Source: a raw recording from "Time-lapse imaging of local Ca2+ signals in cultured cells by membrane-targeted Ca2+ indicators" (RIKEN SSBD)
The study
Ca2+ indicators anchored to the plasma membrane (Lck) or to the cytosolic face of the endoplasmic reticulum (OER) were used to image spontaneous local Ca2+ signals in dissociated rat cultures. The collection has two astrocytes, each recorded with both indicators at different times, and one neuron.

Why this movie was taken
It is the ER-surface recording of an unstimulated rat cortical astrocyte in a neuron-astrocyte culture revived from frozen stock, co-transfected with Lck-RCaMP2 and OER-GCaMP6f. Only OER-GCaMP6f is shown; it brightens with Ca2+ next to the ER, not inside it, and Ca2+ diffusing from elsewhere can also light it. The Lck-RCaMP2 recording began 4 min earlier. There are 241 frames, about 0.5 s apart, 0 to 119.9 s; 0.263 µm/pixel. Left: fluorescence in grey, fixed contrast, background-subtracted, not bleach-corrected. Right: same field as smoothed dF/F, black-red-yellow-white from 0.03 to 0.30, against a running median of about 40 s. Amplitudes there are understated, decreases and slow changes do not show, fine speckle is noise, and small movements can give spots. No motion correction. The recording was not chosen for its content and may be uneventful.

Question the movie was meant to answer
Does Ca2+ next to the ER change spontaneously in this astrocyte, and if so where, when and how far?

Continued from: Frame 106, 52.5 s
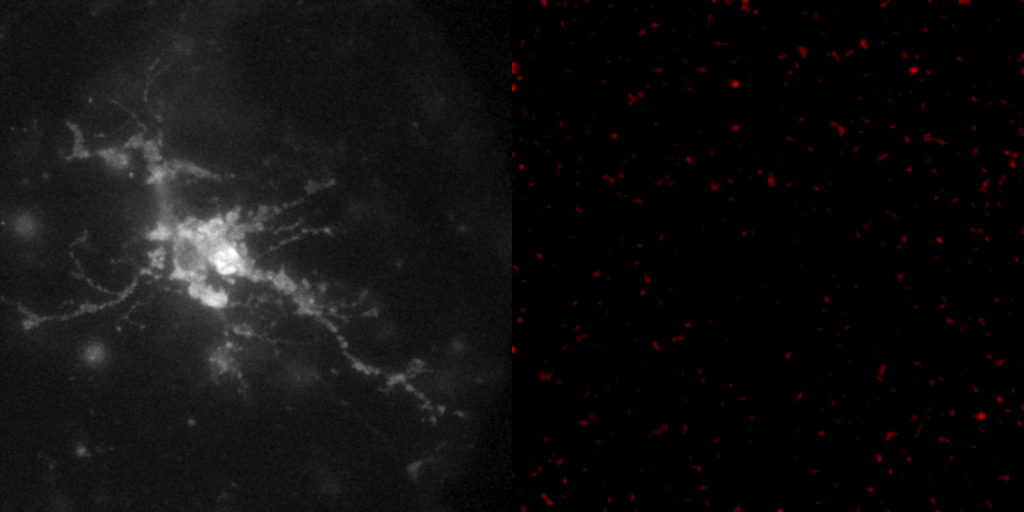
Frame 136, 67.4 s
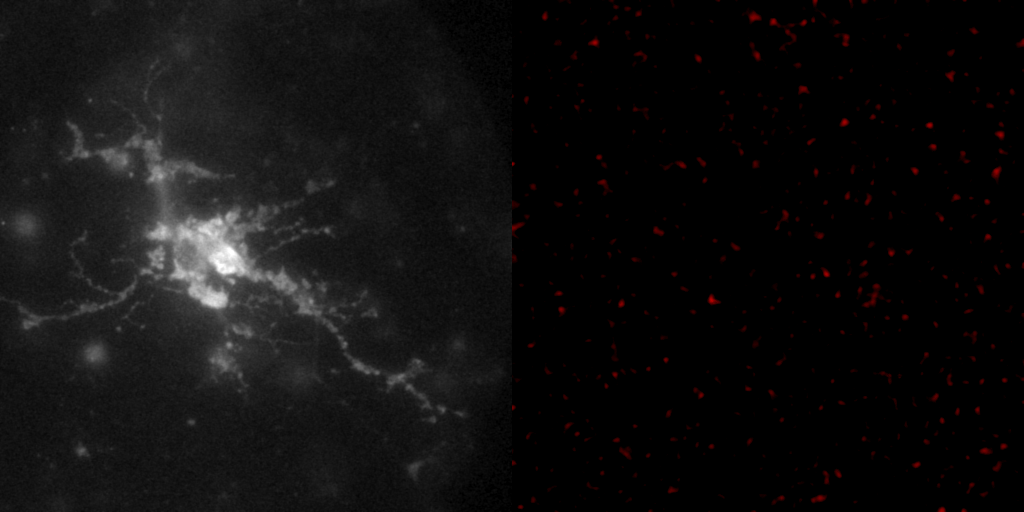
The astrocyte gives its clearest Ca2+ activity so far: four local events in 6 s, one of which travels. At 58.5 s an ER-rich lobule at the edge of the soma, facing the thin processes, brightens by 13% over about 6 µm and fades by 60 s. At 60.4 s Ca2+ rises in the middle of the thin process on that side, in a patch about 4 µm long. By 60.9 s it covers about 16 µm, and at 61.4 s it reaches the outer swelling, while the middle is already fading. The signal therefore runs mainly outward, at roughly 15 to 20 µm/s, and barely toward the soma.

This order suggests ER release recruiting its neighbours through IP3 receptors and Ca2+-induced release, although Ca2+ entry could add to it. The soma-ward side failing to follow implies a less excitable stretch there. The outer swelling rises again, alone, at 63.9 s and fades by 65 s, so this ER had recovered enough for a second event within 2.5 s.

Meanwhile, a fine, faint branch that leaves the proximal long process brightens by about 50% over 7 µm at 62.9 s and is at rest by 64.4 s. The quiet gaps in space between the sites show no wave linking them. The soma shows no broad rise, and the fork no sustained signal.

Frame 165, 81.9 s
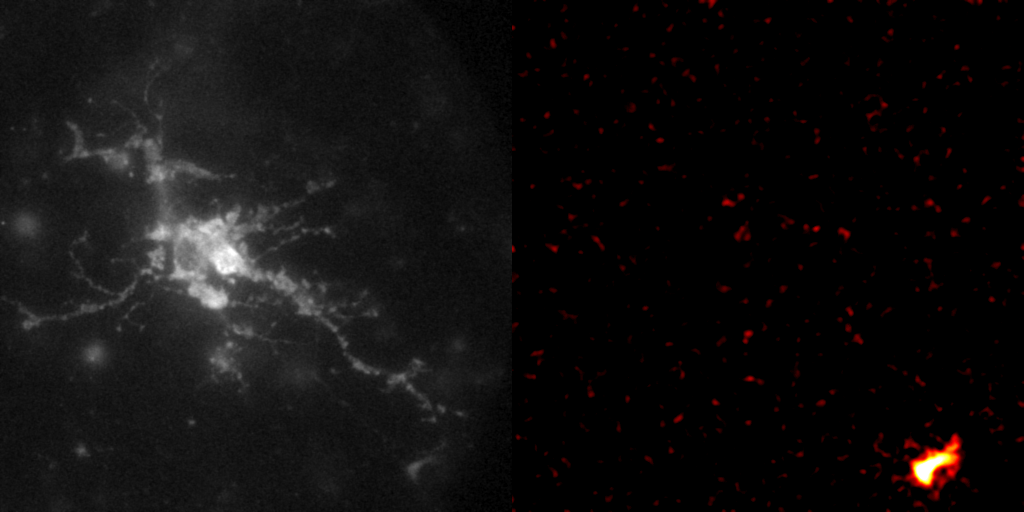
The astrocyte's strongest Ca2+ event yet starts in a terminal-like structure beyond the tip of its long distal process. The structure is at rest at 80.9 s; by 81.4 s its raw fluorescence is about 70% higher and the dF/F saturates, over about 15 µm, and by 81.9 s it is already falling. The streak toward the long process's tip follows: its far end is near rest at 81.4 s and about 25% up at 81.9 s, so Ca2+ reaches it last. Nearby ER does not change, so movement fits poorly.

A rise this fast could reflect IP3 receptors opening together and recruiting neighbours by Ca2+-induced release; entry across the plasma membrane could contribute. A thin, faint ER strand runs back from the structure to the proximal long process, and the membrane-targeted recording of the same field shows membrane along this strand and the streak. The structure is therefore probably the astrocyte's own, although a touching second cell is not excluded. The signal enters neither the strand beyond its last few micrometres nor the long process.

Earlier, two fine twigs on the other side of the soma rise briefly by 14 to 20%, at 69.9 s and 80.4 s, each at rest again within about a second. A weak spot at the upper soma edge, lasting from about 78 to 80 s and recurring, shows no broad rise and may be ER shifting.

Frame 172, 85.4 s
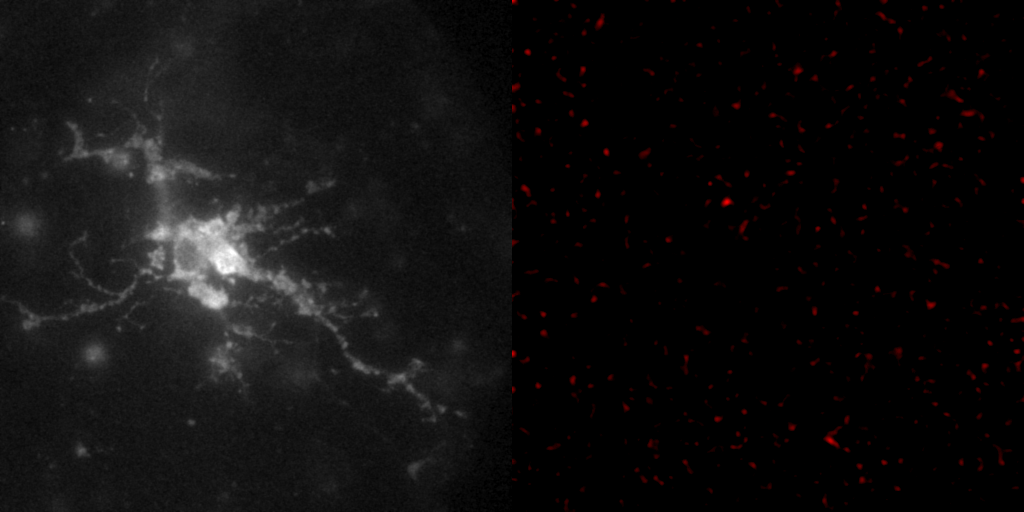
The terminal-like structure clears its Ca2+ within about 1.5 s, more slowly than it rose. Its raw signal falls from about 50% above rest at 81.9 s to 25% at 82.4 s, 11% at 82.9 s and near rest by 83.4 s, halving in roughly 0.6 s. The main body and the streak fade together in place, and nothing enters the long process. Release or entry probably stopped early, and buffers, diffusion and pumps then removed the Ca2+. Indicators of this family release Ca2+ at roughly 1 to 5 per second at 20 °C [PMC5138832], so the indicator's own unbinding may set much of this decay and the Ca2+ pulse itself may have been shorter.

The brevity leaves the source open. Mice lacking the type 2 IP3 receptor have fewer astrocyte microdomain events, yet keep those that start quickly after nearby synaptic activity [PMC8533159], so both ER release and entry across the plasma membrane can serve fine processes.

The astrocyte's soma shows no broad rise. The weak spot at its upper edge recurs from 83.9 to 85.4 s without spreading; a slow local shift of ER there, or tiny release, remains possible.

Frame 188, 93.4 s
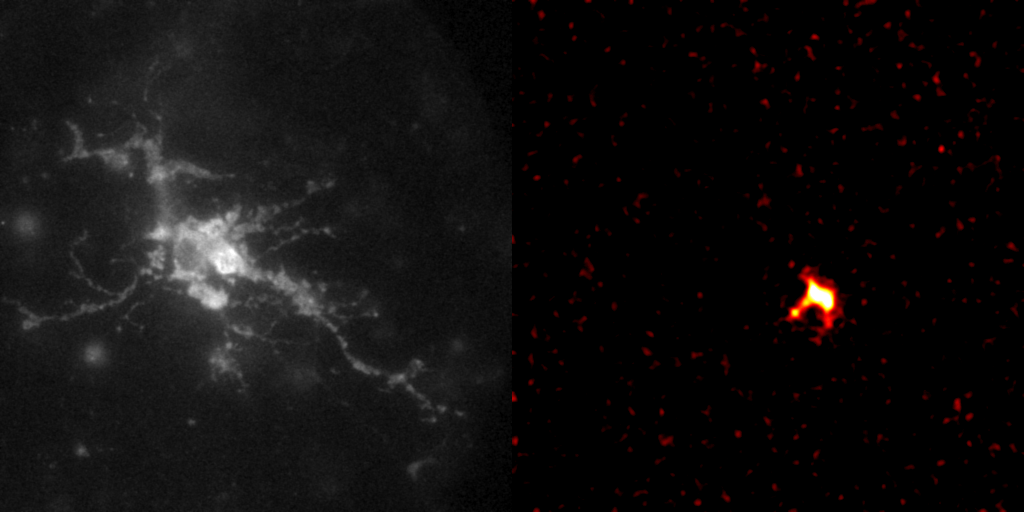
The astrocyte produces two more clear Ca2+ events on its own branches, seconds apart. The thin curved branch on the opposite side of the soma from the long process is at rest at 89.9 s. At 90.4 s Ca2+ rises by about 20% along its middle stretch, and by 90.9 s it has reached the tip, covering about 20 µm of branch in a shape that follows it. As in the neighbouring thin process, the signal spreads outward and not into the stem toward the soma, which suggests that the thin outer ER is the more excitable part, or that the thicker stem dilutes the Ca2+. It is much weaker by 91.9 s and nearly gone by 92.9 s, with faint spots left at 93.4 s.

The proximal long process, still at rest at 92.9 s, then shows a saturating rise at 93.4 s, about 15 µm across and about 40% at its centre, with arms toward its side branches.

ER release through IP3 receptors, amplified by Ca2+-induced release, probably contributes, especially where the signal spreads, but local entry could look the same in such small volumes. The soma between the two sites stays quiet, so no visible wave links them. Each may have reached threshold independently, or transmitter from nearby neurons may have triggered both.

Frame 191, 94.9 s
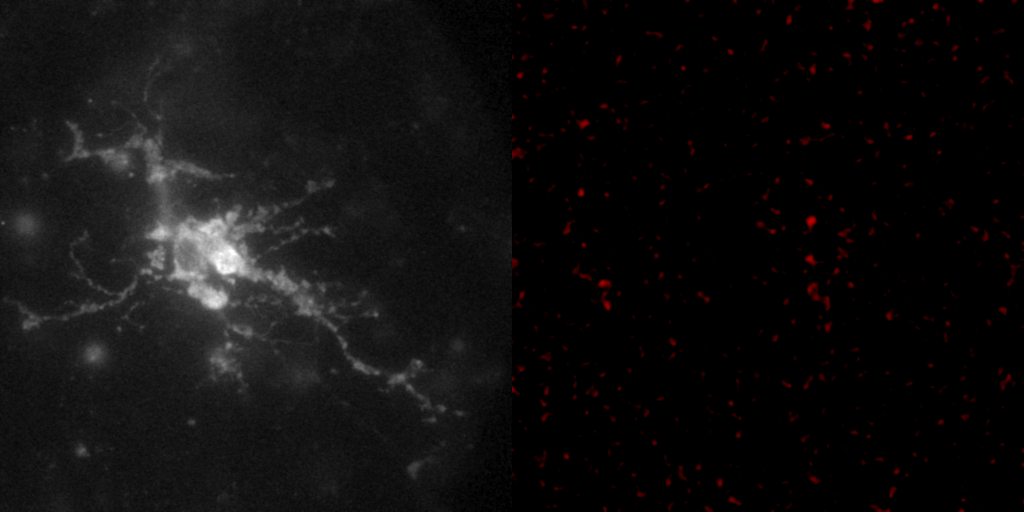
The astrocyte ends its Ca2+ event in the proximal long process within about 1.5 s, without passing it to the soma or the distal branch. OER-GCaMP6f still reports a strong core at 93.9 s, but by 94.4 s only a weak, broken patch remains, and by 94.9 s just scattered spots near the speckle level. The arm toward the soma-side branchlets is lost first. The outer arm behaves differently: at the origin of the fine branch that leaves the process here, the signal peaks at 93.9 s, half a second after the centre, and is still about 17% up at 94.4 s. Ca2+ therefore probably moved a few micrometres into this branch, by diffusion or by recruiting ER there, before it died out.

Release or entry has probably stopped in the core, leaving buffering, diffusion and Ca2+ pumps to clear a small volume; indicator unbinding may limit the visible decay. The failure to go farther could reflect sparse release sites, IP3 too low to sustain recruitment, or dilution in the thicker process.

On the opposite thin curved branch, weak spots linger through 94.9 s, up to about 15% above rest at one stretch. They could be a residual Ca2+ tail or small new releases.

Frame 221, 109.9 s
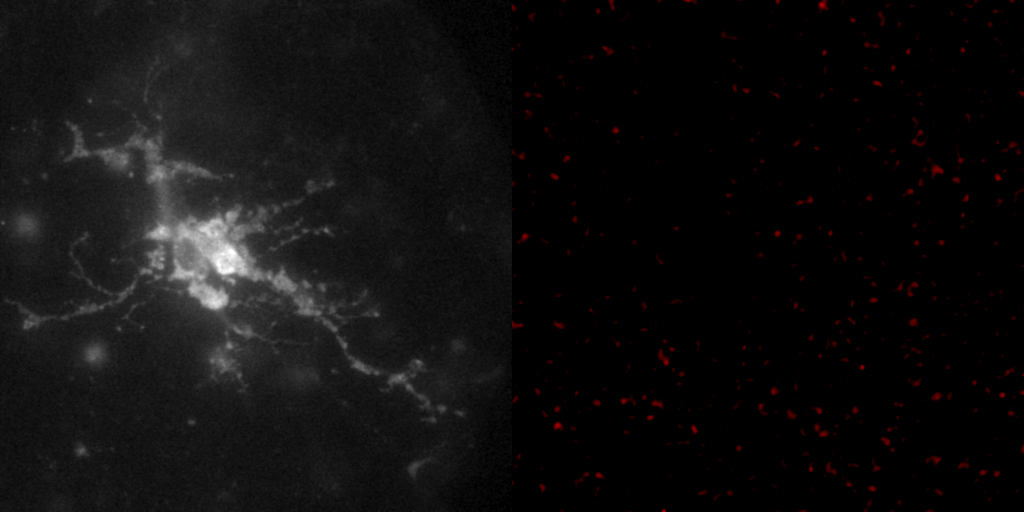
The astrocyte is back at rest, with no new Ca2+ event next to its ER from about 96 to 109.9 s. The last spots over the proximal long process are gone, so Ca2+ there has been cleared to within the noise, probably by buffering, SERCA and plasma-membrane pumps. The weak spots on the opposite thin curved branch do not persist either, which favours a fading tail over continuing release. The fork, the terminal-like structure and the soma also stay at speckle level.

This pause resembles the one between about 70 and 80 s, so it needs no special cause. Activity comes in loose groups: four events from 58.5 to 64.4 s, then four from 80.4 to 94.9 s, each group spread over separate sites. Shared triggers, such as transmitter from bursts of neuronal activity, could group them, but so could chance with this few events. The quiet could likewise reflect Ca2+-inactivated IP3 receptors or simply no new trigger. The outer swelling's second rise, 2.5 s after its first, shows that at least some of this ER recovers much faster than the pause lasts.

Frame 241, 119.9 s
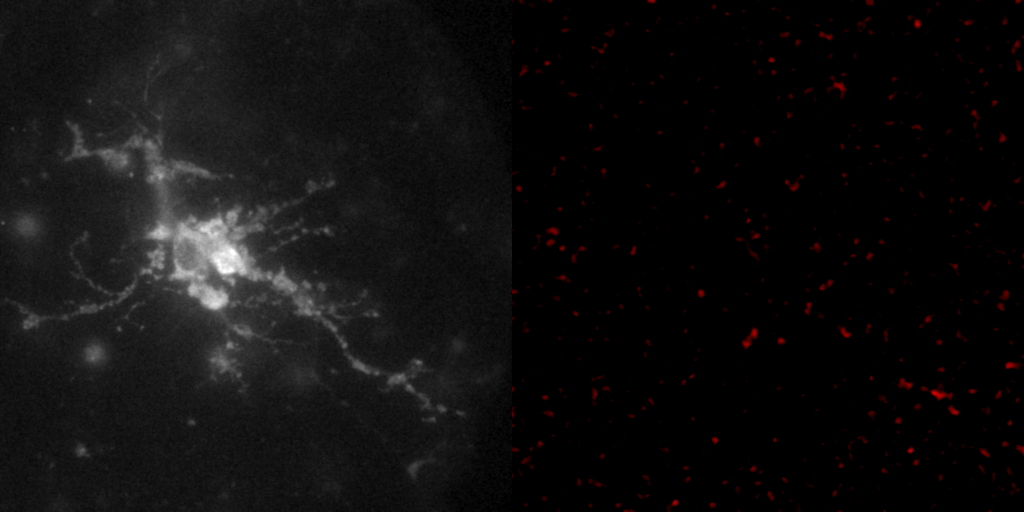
The astrocyte gives another brief Ca2+ event at 113.4 s, in the fine, faint branch that leaves its proximal long process. The signal lies where this branch bends, beside the dim out-of-focus area. It is about 6 µm across, rises by about 20% within half a second, is half as strong at 113.9 s and is at rest by 114.4 s. It follows the branch to both sides of the bend, and the same branch was active farther out at 62.9 s and leads to the terminal-like structure, so it is probably the astrocyte's own. ER release or local entry could both produce it.

The astrocyte's distal process may be starting a signal as recording ends: a spot just beyond the fork at 118.4 s persists at 119.9 s and joins a weak chain toward the tip. It is only about 7% above rest, so noise or shifting ER remains possible.

Overall, the astrocyte shows spontaneous, local Ca2+ rises next to ER in its branches, and one at the soma's edge, lasting one to a few seconds and reaching roughly 4 to 20 µm. In two thin processes the rise spreads outward; none visibly invades the soma. IP3-receptor release probably contributes, but this sensor alone cannot exclude entry.

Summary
This astrocyte's ER extends from the soma into thin branches, where OER-GCaMP6f reports Ca2+ at its cytosolic face. In astrocytes generally, IP3 receptors release ER Ca2+, neighbouring receptors can amplify it, and pumps clear it.

For about 45 s the astrocyte showed only doubtful or very small signals; the slow spot at the distal fork (10 to 21 s) fits ER rearrangement better than Ca2+. Brief local rises then followed:
- Small twig, 46.0 s, and curved-branch tip, 51.0 s (about 15% each).
- ER lobule at the soma's edge, 58.5 s.
- Thin process opposite the fork, 60.4 s: it spread outward to the outer swelling by 61.4 s, at roughly 15 to 20 µm/s. The swelling rose again at 63.9 s.
- Fine branch of the proximal long process, 62.9 s and, nearer its origin, 113.4 s.
- Another twig, 80.4 s, and the terminal-like structure, 81.4 s (about 70%, the strongest).
- Thin curved branch, 90.4 s, spreading to its tip by 90.9 s.
- Proximal long process, 93.4 s.

Most reached full strength within half a second to a second and faded over 1 to 2.5 s. The soma showed no broad rise.

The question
Largely answered. Ca2+ next to the ER does change without an applied stimulus, mainly in thin processes, over about 4 to 20 µm, with about ten clear events from 46 to 114 s. Weaker candidates at 16.0, 20.0, 36.5 and 69.9 s may be smaller ones. Two events travelled outward along their own process; no wave linked different sites or invaded the soma. The terminal-like structure is probably this astrocyte's own, because a faint ER strand joins it to the proximal long process and the membrane-targeted recording shows membrane along that path.

The movie does not separate ER release from entry, and two minutes give only a rough event rate. The running median hides slow changes.

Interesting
1. ER changes shape during the recording. At the fork one half of a swelling brightens while the other dims, with no rise in the total; the soma's lower lobe goes from blocky at 0.0 s to rounder by about 80 s. The field as a whole drifts by less than 0.1 µm, so local ER remodelling or slight cell shape or focus change is likelier than stage drift. A Ca2+-insensitive ER marker in a second channel would separate this from Ca2+.

2. Events spread toward process tips and stop toward the soma, in both the thin process and the curved branch. Denser release sites, higher resting Ca2+ or IP3 in thin parts, or dilution in thicker stems could cause this. I am confident of the direction, although two cases are few. Graded IP3 uncaging along one process, IP3-receptor staining and store depletion with thapsigargin could test it.

3. The same structures were active in the Lck-RCaMP2 recording begun 4 min earlier: the terminal-like structure and the curved branch both fired there. They may be lasting hot spots, with local clusters of release or entry channels or active neighbouring synapses. Simultaneous two-colour imaging would show whether the membrane or the ER signal comes first.

